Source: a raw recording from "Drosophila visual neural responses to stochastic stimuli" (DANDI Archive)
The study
The authors altered ion channel expression in single cell types of the fly motion-detection circuit and asked how the timing of excitatory and inhibitory inputs relates to the speed tuning of motion detection. Mi1 neurons are excitatory medulla inputs to T4, the direction-selective cells for light edges.

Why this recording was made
It is one of many two-photon recordings of the circuit's neurons, from control and manipulated flies shown visual stimuli. Here a living female fly carries a dominant-negative Shaker potassium channel in Mi1. Mi1 expresses GCaMP6f, which brightens as calcium rises. One greyscale fluorescence panel shows part of the optic lobe; no structures are labelled. The clip lasts 59.69 s (195 frames, about 0.31 s apart), each frame averaging 4 raw frames, so faster changes are blurred. Times assume 13 Hz; the series header says 3 Hz, taken to be an error. It is an excerpt (raw frames 7477-8256 of 11368). The stimulus and its times during the clip are not stored. Scale and orientation are not recorded. Frames appear already motion-corrected, which can leave black margins and jumps; bleaching is uncorrected. Horizontal stripes or uniform flicker are probably stray stimulus light. The clip was not chosen for its content and may be uneventful.

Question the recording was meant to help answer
How does calcium in Mi1 neurons change over time during visual stimulation when their Shaker channels are disrupted?

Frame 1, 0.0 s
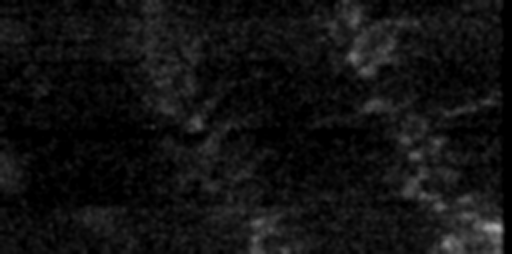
The GCaMP6f signal comes from Mi1 neurons in the optic lobe, where each medulla column normally has one. From other work, photoreceptors drive the lamina cell L1, whose glutamate inhibits Mi1. When light increases, L1 hyperpolarizes and releases less glutamate, so Mi1 is freed from inhibition, depolarizes and admits calcium. This is not the only route: Mi1 keeps normal light-on responses when its own GluClα glutamate receptor is disrupted, and GABA inhibition also shapes light-on responses [PMC6845231]. Mi1 receives L1 input in medulla layers M1 and M5, and its M9/10 terminals excite T4 with acetylcholine. Shaker is a fast, inactivating potassium channel that opens on depolarization and helps curb and shorten it. Its channels are tetramers, so dominant-negative subunits can disable many of them. The experiment asks whether Mi1 calcium then rises higher, lasts longer or follows light changes differently.

At this moment most visible neurites carry a weak signal, consistent with low calcium, although one frame cannot separate activity from expression level or depth. Small beaded clusters are probably arbor varicosities cut by the imaging plane, and the thin strand near them is probably a connecting neurite. A brighter cluster at the border of the field may hold more calcium or simply more indicator. Without labels I cannot assign layers, and whether light is stimulating these cells now is unknown.

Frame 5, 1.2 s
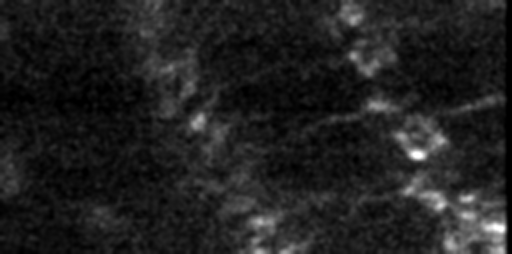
Mi1 calcium probably rose twice in about a second. The GCaMP6f signal roughly doubles by 0.3 s across several neighbouring arbors, falls back at 0.6 s, starts to recover at 0.9 s, then climbs again by 1.2 s, most strongly in one varicosity of a cup-shaped arbor. The second arbor band brightens at both times too, by a smaller amount but a similar factor. Such shared timing would fit columns receiving a common change in L1 inhibition, with depolarization opening calcium channels and the fall reflecting calcium clearance plus indicator decay. The uneven gain within one arbor may reflect local calcium entry or indicator content.

The cup also looks more complete than at 0 s, so small depth shifts could contribute to the brightening. The beaded clusters now resolve into repeated arbors in two bands, with thin neurites running between them, suggesting two layers of Mi1 branching. Dim rounded patches beyond the second band are probably cell bodies. If so, the second band is probably M1 and the first M5, with neurites leaving the first band's outer side toward M9/10. Without stimulus times or a control, neither rise can be tied to light or to Shaker loss.

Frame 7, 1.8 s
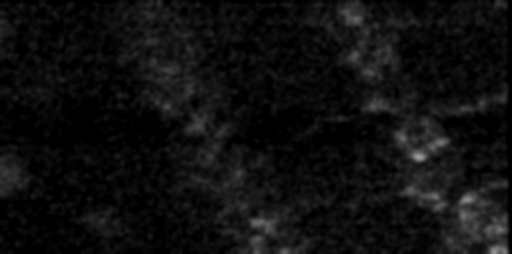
Mi1 calcium probably stayed high for about 0.3 s and then fell across many arbors together. The cup-shaped arbor and its brightest varicosity hold their GCaMP6f signal through 1.5 s, while a few neighbours already dim and the edge arbor, at the field border beyond the ring, still rises. By 1.8 s the cup, the adjoining arbors, the connecting neurites and the second band have lost roughly a third to a half of their signal. A light decrease could do this: L1 would release more glutamate, opening chloride channels, hyperpolarizing Mi1, closing its calcium channels and letting pumps clear the calcium. The drop within one frame is probably close to the fastest this recording can show, so these cells can still end a calcium rise quickly, perhaps using potassium channels other than Shaker.

However, the cluster farthest along the first band also changes form at 1.8 s, and a cell-body-like patch beyond the second band dims less. A depth shift may therefore account for part of the fall, and the darker background suggests that less stray light could add to it.

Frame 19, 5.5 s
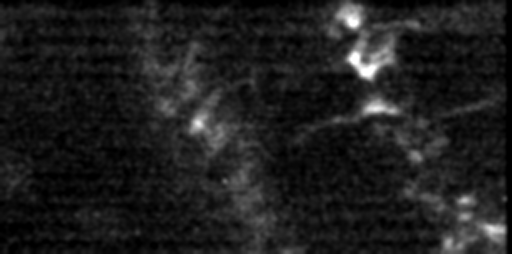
Mi1 columns now appear to be driven separately, with calcium rising in some neighbours but not others. After a low at 2.2-2.5 s, GCaMP6f at 2.8 s doubles in the edge arbor and the ring beside it and in the near half of the second band, just as stray-light stripes appear. It stays up at 3.1 s, fades by 3.7 s, recovers through 4.6 s, dips again, and peaks at 5.5 s. By then a small wedge-shaped arbor and its inner neurite have brightened together, as expected if calcium rises throughout one cell, while the once-bright cup stays weak. A depth shift alone poorly explains repeated rises in the same arbors, though it may explain why the neurites look sharper.

This weakens my earlier idea of one input change shared by all columns. Patterned light probably reaches different points in visual space, and the stripes suggest that the display changed state just before the first rise. The near second band is brighter at 3.1 s than at 5.5 s, although the edge arbor and ring are not, so the two layers do not simply scale together. Calcium still falls within about 0.6 s despite Shaker disruption.

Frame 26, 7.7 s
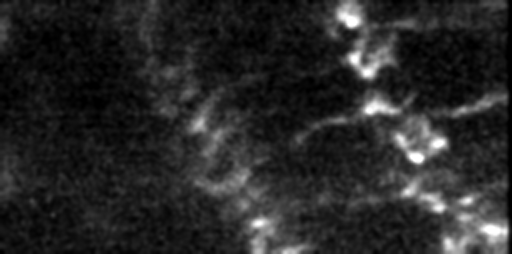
Mi1 calcium rose in nearly all columns, ebbed most at the far end, and then returned from that far end first. GCaMP6f rises across both bands at 5.8 s, including the cup that was weak at 5.5 s. It declines to a low at 6.8-7.1 s in the wedge, cup, far cluster and second band, while the edge arbor stays fairly bright. At 7.4 s the far cluster doubles and the cup, the arbor beyond it and the second band's far end also rise, whereas the edge arbor, ring and wedge do not. These join by 7.7 s, when the wedge's neurite is bright too, but the ring recovers less than at 5.8 s.

The second band matches this: the near arbors favoured at 5.8 s stay weak, and those at its far end brighten. Matching shifts in two layers fit calcium following depolarization through whole columns, probably as patterned light reaches new points in visual space. Stripes fade as this rise begins, so the display probably changed state. The broad rise suggests that common drive also exists, so I overstated separate driving earlier. However, a newly visible curved arbor in the second band suggests some depth shift.

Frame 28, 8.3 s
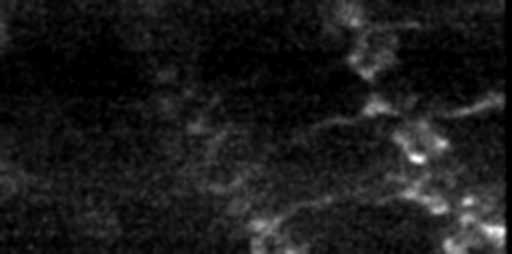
Mi1 calcium is falling again in most columns, but unevenly. The edge arbor loses more than half its GCaMP6f signal from 7.7 to 8.3 s, and the ring and wedge lose about half. The cup keeps one bright varicosity, and the far cluster dims by only about a quarter. The far columns also led the rise at 7.4 s, so they were driven both earlier and longer than the edge-side columns. A light pattern covering their part of visual space for longer could explain this. Alternatively, far cells may respond more strongly, and the persistent varicosity may simply hold more indicator or clear calcium more slowly. The fall over about 0.6 s again shows that Mi1 can end a calcium rise despite Shaker disruption.

The second band mostly dims by 8.0 s. As it does, a curved neurite becomes clearer between an arbor there and the far part of the first band, supporting the idea that single Mi1 cells span both layers. Its appearance amid general dimming, with a looped arbor emerging at its end, points to a depth shift more than local calcium entry.

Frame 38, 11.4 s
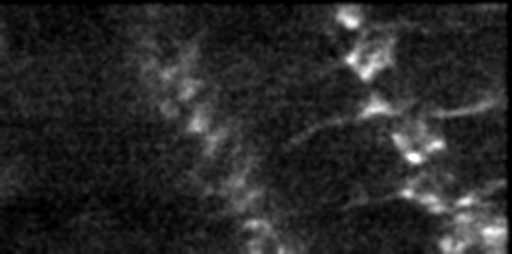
Mi1 calcium stayed fairly low for about 1.5 s, then rose in many columns together twice. From 8.6 to 9.8 s GCaMP6f shows only modest ups and downs, with the far cluster highest relative to its usual level. At 10.2 s the edge arbor more than doubles within one frame and the ring, wedge, cup and near second band rise with it. All subside by 10.8 s and are bright again by 11.4 s. Light increases over a wide patch of visual space could relieve inhibition of these cells and open calcium channels that quickly. No sweep between neighbours is visible in either rise.

The cup's brightest varicosity dims and recovers with its arbor while remaining the brightest, which could reflect richer indicator, higher resting calcium or stronger local entry.

The looped arbor at the far end of the second band gains little at 11.4 s, and its curved neurite has faded. Its column may be driven differently, but a new black margin at 11.4 s shows the tissue shifting in the field, so a depth change could contribute.

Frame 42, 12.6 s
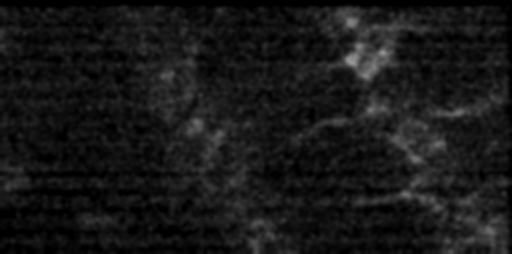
Mi1 cells held high calcium for roughly 0.6 s and then lost about half of it in one frame. GCaMP6f stays bright in both bands through 12.0 s, while the wedge's neurite can be traced almost to the second band, further evidence that one cell spans both layers. By 12.3 s the second band and the far cluster are fading, but the ring and the cup's brightest varicosity hold. By 12.6 s nearly every arbor is dim, the ring least. Renewed inhibition over many columns could close Mi1 calcium channels and let pumps clear the calcium. Stray-light stripes return at 12.3 s, about 10 s after they first appeared, so the fall probably accompanies a change in the display.

The arbors keep their outlines and the wedge's neurite dims less than varicosities, so a depth shift explains little and calcium probably swings more at varicosities here. The cup's varicosity loses more than half its signal and comes close to the rest of its arbor, which fits strong local calcium entry better than richer indicator.

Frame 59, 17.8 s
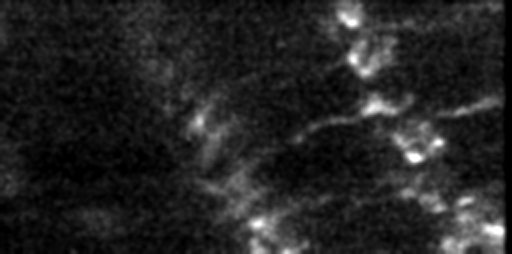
Mi1 calcium rebuilt in stages, with neighbouring columns out of step. After a brief partial rise in the ring and near second band at 13.2 s, GCaMP6f falls back to 14.2 s. At 14.5 s the cup, the arbor beyond it and the far cluster rise first; the edge arbor and ring follow at 14.8 s, and all slip back by 15.4 s. At 16.0 s the edge arbor, ring and far cluster are bright while the cup between them is weak; the cup catches up from 16.9 s and is strongest at 17.8 s, with the wedge and its neurite. This mixed order suits patterned light better than one sweep. Stripes persist to 17.2 s and are gone by 17.5 s, about 5 s after they began, so the last gain comes as the display changes state.

The cup's same varicosity leads each rise and another joins it, supporting strong local calcium entry. The far cluster stays bright from 16.0 to 17.8 s, through either sustained drive or slower repolarization without Shaker; a control would be needed to decide. The second band's far end also brightens late, but its changed arbor outlines suggest that depth contributes there.

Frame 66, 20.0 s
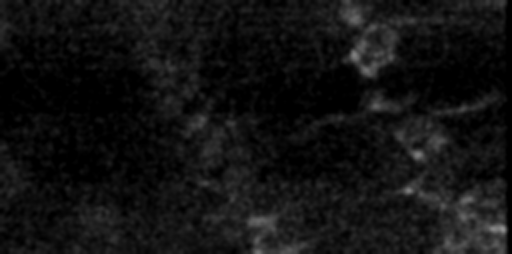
Mi1 calcium fluctuated several times in many columns together before falling to a low. GCaMP6f drops across both bands from 17.8 to 18.5 s, recovers at 18.8 s almost fully in the ring, wedge and far cluster and less in the cup, then dips again. It holds at an intermediate level at 19.4-19.7 s and falls by about half between 19.7 and 20.0 s. The second band follows the same course. Because near and far columns now move together, light changes over many columns would fit better than a local pattern, and stripes are absent throughout.

The far cluster's dimming at 18.5 s and prompt return favour sustained drive over slow repolarization as the reason it stayed bright earlier. These cells can halve a calcium signal within one frame despite Shaker disruption, though whether control cells are faster is unknown.

The last fall is probably not all calcium. The ring shows a more closed outline, suggesting a depth shift. The wedge's neurite stays traceable but fades about as much as the arbors, which limits my earlier claim that neurites dim less than varicosities.

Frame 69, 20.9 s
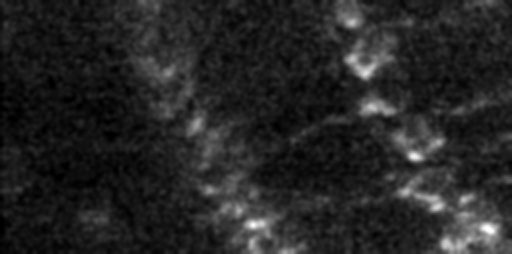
Mi1 calcium stayed low for another 0.6 s and then about doubled in nearly every visible column. GCaMP6f remains low at 20.3-20.6 s. By 20.9 s the edge arbor, ring, wedge, cup, the arbor beyond the cup and the far cluster are all bright, and the second band rises with them. A gain within one frame across both layers suggests that inhibition was relieved over many columns at once, depolarizing whole cells, with no sweep between neighbours that I can resolve. Stripes are still absent, so this joint rise belongs to the same display state as the joint swings before it.

The cup's usual varicosity again gains most, and the wedge's neurites gain less than its arbor, so calcium may swing more at varicosities, although blur makes the comparison uncertain.

Not all of the gain need be calcium: arbors look smeared at 20.6 s and the ring's outline has opened, so movement and depth may contribute. The background also brightens, but the arbors still double after allowing for it.

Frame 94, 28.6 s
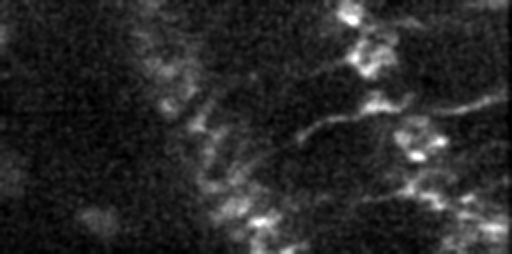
Mi1 calcium stayed high in most columns to 22.5 s, with one brief dip, then fell most at the far end while the edge arbor stayed bright. GCaMP6f drops as stripes return at 22.5 s, and by 23.4 s the wedge, cup and far cluster are weak. At 24.9 s nearly every column in both bands surges and drops again within a frame. From 25.5 to 27.1 s the edge arbor and cup are strong while the far cluster stays low. At 27.4 s, as stripes fade, the far cluster and the arbor beyond the cup rise too, and both bands remain bright to 28.6 s.

Far columns therefore again lose calcium while stripes are present and regain it when they go, whereas the edge arbor keeps a high level throughout. The two ends probably view different parts of the display, though stronger baseline drive at the edge is possible.

From 27.4 to 28.6 s the wedge's neurite is very bright on both sides of its arbor and reaches faintly toward the second band; another leaves the ring in the same direction. This supports cells spanning layers, with calcium rising in neurites too, so I overstated varicosity dominance.

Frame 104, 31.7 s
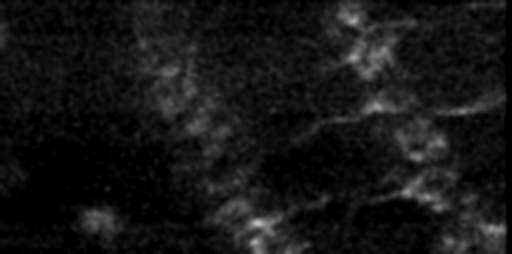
Mi1 calcium fell and recovered across many columns, then about halved in a single frame. GCaMP6f is high in both bands at 29.5 s, drops by 30.2 s and recovers unevenly by 30.8 s, most at the far end of the second band and in the arbor beyond the cup. By 31.4 s the edge arbor, ring, wedge and cup are fully bright again as well. Nearly all arbors then fall to roughly half by 31.7 s. Stripes are absent, and the shared rises and falls fit light changes over many columns. Such a fall is steep for GCaMP6f, so these cells still end calcium rises quickly despite Shaker disruption.

At 31.7 s the cup's usual varicosity loses about half its signal while the wedge's neurites lose about a third to two fifths, a modest difference.

A neurite becomes clearer between the second band's far arbor and the arbor beyond the cup, as at 8.3 s, probably linking one cell's two layers. Its emergence during dimming suggests a depth shift. The isolated cell-body-like patch brightens by 30.8 s and falls less than the arbors at 31.7 s, which also suggests that focus is changing.

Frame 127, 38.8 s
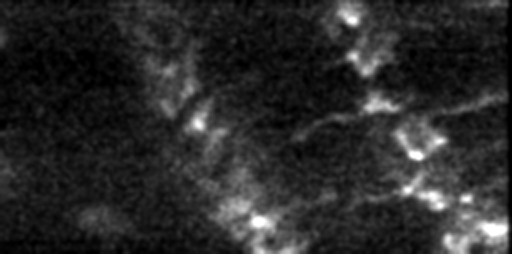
Mi1 calcium sank to a deep low over about 2 s and returned in one set of columns, then in another. After a partial recovery at 32.0-32.3 s, GCaMP6f declines in both bands to 34.2 s as stripes return, leaving the edge arbor brightest, as at 23.4 s. At 34.5-35.1 s the edge arbor, ring and near half of the second band surge, while the far cluster and the second band's far end lag. Most columns dim by 36.3 s, and the edge arbor leads again at 36.9 s. The far half of both bands builds from 37.5 s, just as the stripes go. A shared dip follows at 38.2-38.5 s, then a twofold rise in one frame. By 38.8 s the cup, the arbor beyond it and the far cluster are at their strongest here, while the ring stays below its earlier peak.

Because the preference shifts toward the far end in both layers, it fits whole columns depolarizing as light changes at new points in visual space. A uniform depth change would not explain this as well. Edge-side columns can rise while stripes are present, but far columns recover strongly only after they go. How Shaker loss shapes these swings remains unclear without a control.

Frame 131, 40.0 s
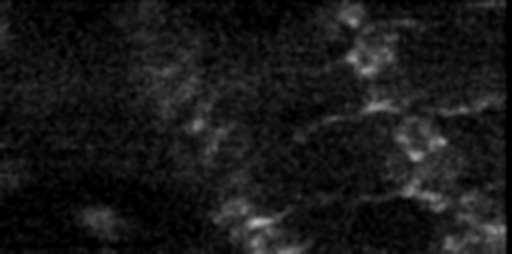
Mi1 calcium fell, rebounded briefly in a different balance of columns, then fell further, all within 1.2 s. GCaMP6f drops in both bands by 39.1 s and stays reduced at 39.4 s. At 39.7 s the ring exceeds its 38.8 s level and the edge arbor matches its own, while the cup, the arbor beyond it and the far cluster regain slightly less. Nearly all lose about half by 40.0 s. Inhibition returning broadly, with brief relief favouring edge-side columns, would fit. The background does not brighten with the rebound, so stray light is an unlikely cause.

The last drop, within one frame, is probably near the limit set by GCaMP6f decay and frame averaging, so these cells still end calcium rises quickly despite Shaker disruption, though a modest slowing could be hidden.

The neurites on either side of the wedge and the one leading from the arbor beyond the cup lose nearly as large a share of signal as the cup's varicosities, so this fall does not support larger calcium swings in varicosities. The ring also looks more closed, so a depth shift probably contributes.

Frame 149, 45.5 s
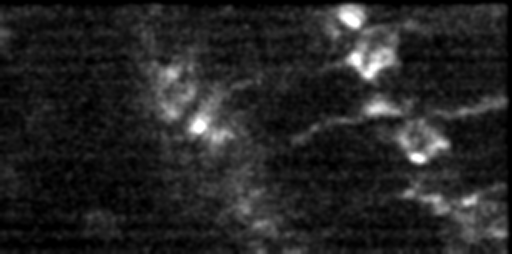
Mi1 calcium fluctuated broadly, collapsed, then rebuilt from the edge arbor toward the far cluster. GCaMP6f rises and falls in both bands from 40.3 to 42.2 s. As stripes return at 42.5 s it drops, and by 42.8 s even the edge arbor is dim, unlike at the 23.4 and 34.2 s lows. The edge arbor and near second band return at 43.4 s, the ring and wedge by 44.0 s, and the cup from 44.6 s; after a brief shared dip at 44.3 s all these are bright by 45.5 s, when the far cluster has regained less. Edge-side columns also led at 2.8 and 34.5-35.1 s, each time with stripes present, so light changes may sometimes cross visual space over 1-2 s. The order is not fixed, however: far columns led at 7.4 and 14.5 s. Faster or stronger responses in edge-side cells alone would not explain that.

The second band's near half strengthens with the ring, and a neurite is now traceable in stretches between them, probably one column's two layers. The second band's far end stays weak, but its linking neurite has vanished, so depth may contribute there.

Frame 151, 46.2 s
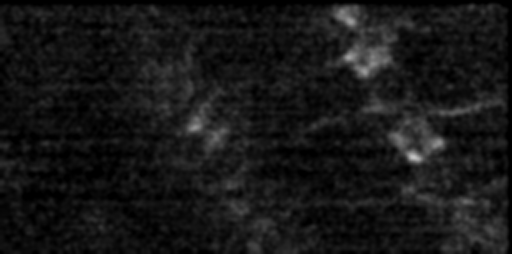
Mi1 calcium fell across nearly all columns at once, although the preceding rise had been staggered from the edge arbor. GCaMP6f drops sharply in both bands by 45.8 s, the wedge and far cluster to about half. By 46.2 s the edge arbor, ring, wedge and second band's near half have faded further, while the cup holds and the far cluster changes little from its low level. The edge-side columns did not clearly fall first, so this decline does not look like the trailing side of a moving pattern. Inhibition returning broadly would fit better, with some remaining drive or slower clearance sustaining the cup. The steep first step again shows fast calcium decline despite Shaker disruption.

At 45.8 s the neurite near the ring that leads toward the second band becomes clearer even as both arbors dim, strengthening the case that they belong to one cell. It fades by 46.2 s, while the wedge's outer neurite stays distinct although its arbor nearly disappears. These mismatches could come from larger calcium swings in varicosities, but a depth shift probably contributes.

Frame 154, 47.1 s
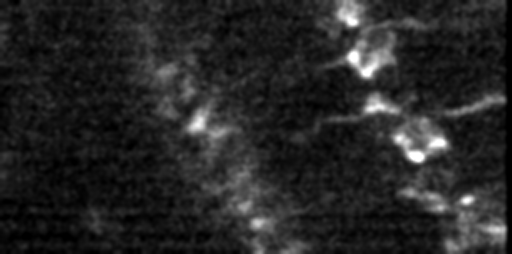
Mi1 calcium stayed fairly low for another 0.6 s, with a brief partial rise, and then rose in nearly every visible column within one frame. GCaMP6f lifts in the edge arbor, ring and cup at 46.5 s, then falls back at 46.8 s, most in the edge arbor. At 47.1 s the edge arbor, ring, wedge, cup and far cluster all surge, and the second band brightens along its length. As at 20.9 s, inhibition relieved over many columns at once would fit. The far cluster no longer lags, though it and the arbor beyond the cup reach a lower level than the cup for their usual brightness. The moving-pattern idea gains no support here.

The wedge's arbor gains by a larger factor than its outer neurite, but the cup's main varicosity does not, so local calcium entry at varicosities cannot be read from this rise alone. Stray-light stripes are still present and no stronger at the peak, so they cannot explain it. A neurite leaving the ring's outer side is already faintly visible before the surge, so sharper focus may add to the gain.

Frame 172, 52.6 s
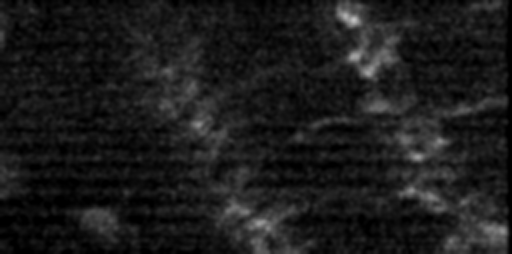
Mi1 calcium stayed high for most of 5 s, with partial ebbs, and then fell in two steps. GCaMP6f is strong in the ring, wedge and cup from 48.0 to 49.5 s and weakens somewhat by 49.8 s. At 50.8 s the arbor beyond the cup, the far cluster and the second band's far end recover strongly, and most other columns are bright again by 51.1 s. Nearly all dim by 51.7 s, rebound at 52.3 s in the edge arbor, cup and far cluster, and then fall together by 52.6 s. Stripes vanish at 47.7 s and return at 52.3 s, so the sustained high again fills the stripe-free interval. Fluctuating light over many columns, then a change of display state, would fit.

At 50.8 s a nearly continuous neurite joins the arbor beyond the cup to the second band's far arbor, and all three brighten together, the best evidence yet that they are one cell. The neurite is still traceable as the arbors dim at 51.7 s. The isolated cell-body-like patch follows a similar course, so either calcium also rises at the cell body or depth contributes to the far-end gain.

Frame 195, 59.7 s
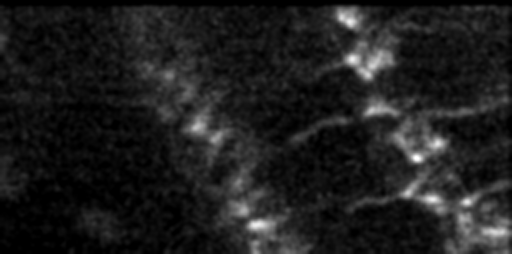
Mi1 calcium stayed low for about 4 s with brief partial rises, then rose and fell repeatedly. GCaMP6f is weak in nearly all arbors from 52.9 s, including the edge arbor, while stripes are present. Small shared rises appear at 54.8 and 55.7 s, and the low returns by 56.0 s. At 57.2 s the cup about doubles while the ring rises more modestly; the far cluster follows through 57.8 s, after the stripes go. Nearly all arbors collapse at 58.5 s, recover at 58.8 s, dip at 59.1 s and are bright by 59.7 s. Far columns are thus again strongest in the stripe-free state. The edge arbor, active during earlier stripes, stays low through these, so its drive varies between repeats. The 58.5 s low lacks stripes, so they do not simply track low calcium.

Several roughly parallel neurites now leave successive first-band arbors, supporting one layer-spanning cell per column. However, the neurite from the arbor beyond the cup is clear only near the first band at 59.7 s, and the isolated patch stays dim, so a depth shift probably affects this peak. Mi1 calcium keeps rising and falling with Shaker disrupted; whether more slowly or strongly than normal needs comparable controls.

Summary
Mi1 neurons carry light-increase signals to T4. From other work, L1 glutamate inhibits Mi1 and brightening relieves that inhibition, though Mi1 also has parallel inputs: disrupting its own GluClα receptor leaves light-on responses intact [PMC6845231]. Here, two bands of arbors joined by thin neurites are probably two layers of the same columnar cells. Dim rounded patches beyond the second band are probably cell bodies, as a bright one is in another recording of this fly, so the second band is probably M1 and the first M5. GCaMP6f reports repeated calcium rises throughout. Stray-light stripes alternate with stripe-free light every 5 s (stripes from about 2.5, 12.3, 22.5, 32.3, 42.5 and 52.3 s), so the display probably changes state on a 10 s cycle. Far columns, from the cup to the far cluster, are about 1.5 times brighter in the stripe-free state, and their combined signal is higher in every such interval than in its neighbours; the edge arbor and ring show no average difference. Some rises are nearly simultaneous (20.9 and 47.1 s). Others start at the edge (2.8, 34.5 and 43.4 s) or at the far end (7.4 and 14.5 s). Depth shifts, and sometimes stray light, probably contribute to individual changes.

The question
The movie answers partly. With Shaker disrupted, Mi1 calcium follows the display's 5 s alternation in far columns; in another recording of this fly, arbor signal about doubles in the stripe-free state. Calcium still rises and falls repeatedly without clear loss of responsiveness over the minute. Signals can double within one frame (20.6-20.9 s) and halve within one (12.3-12.6, 19.7-20.0 and 39.7-40.0 s). Other potassium channels may be ending depolarization, but this was not tested. Frame averaging and GCaMP6f decay could hide modest slowing. What the display showed is unknown, and the one control recording examined was too dim and noisy to compare, so this cannot show whether Shaker loss makes responses larger, longer or differently tuned.

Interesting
Columns move together more in the stripe-free state, when background light also flickers, and differ more when stripes are present. Whole-field light changes versus a pattern or steady background could explain this. I am fairly sure of the difference but unsure of the cause. Mapping each column's receptive field and replaying the recorded stimulus would test it.

Varicosities swing by about threefold between high and low frames, the wedge's neurites by nearly as much, and the linking neurites by about twofold. Calcium entry may be stronger at varicosities, but blur and focus could produce the difference, so I am unsure. A calcium-insensitive red label and channel tagging would help.

The two bands do not always scale together: the near second band is brighter at 3.1 s than at 5.5 s, while the edge arbor and ring are not. Layers of one cell might regulate calcium separately, perhaps through local inhibition. I am least sure here, since depth is a strong alternative. Rapid volumetric imaging of single labelled Mi1 cells would decide.

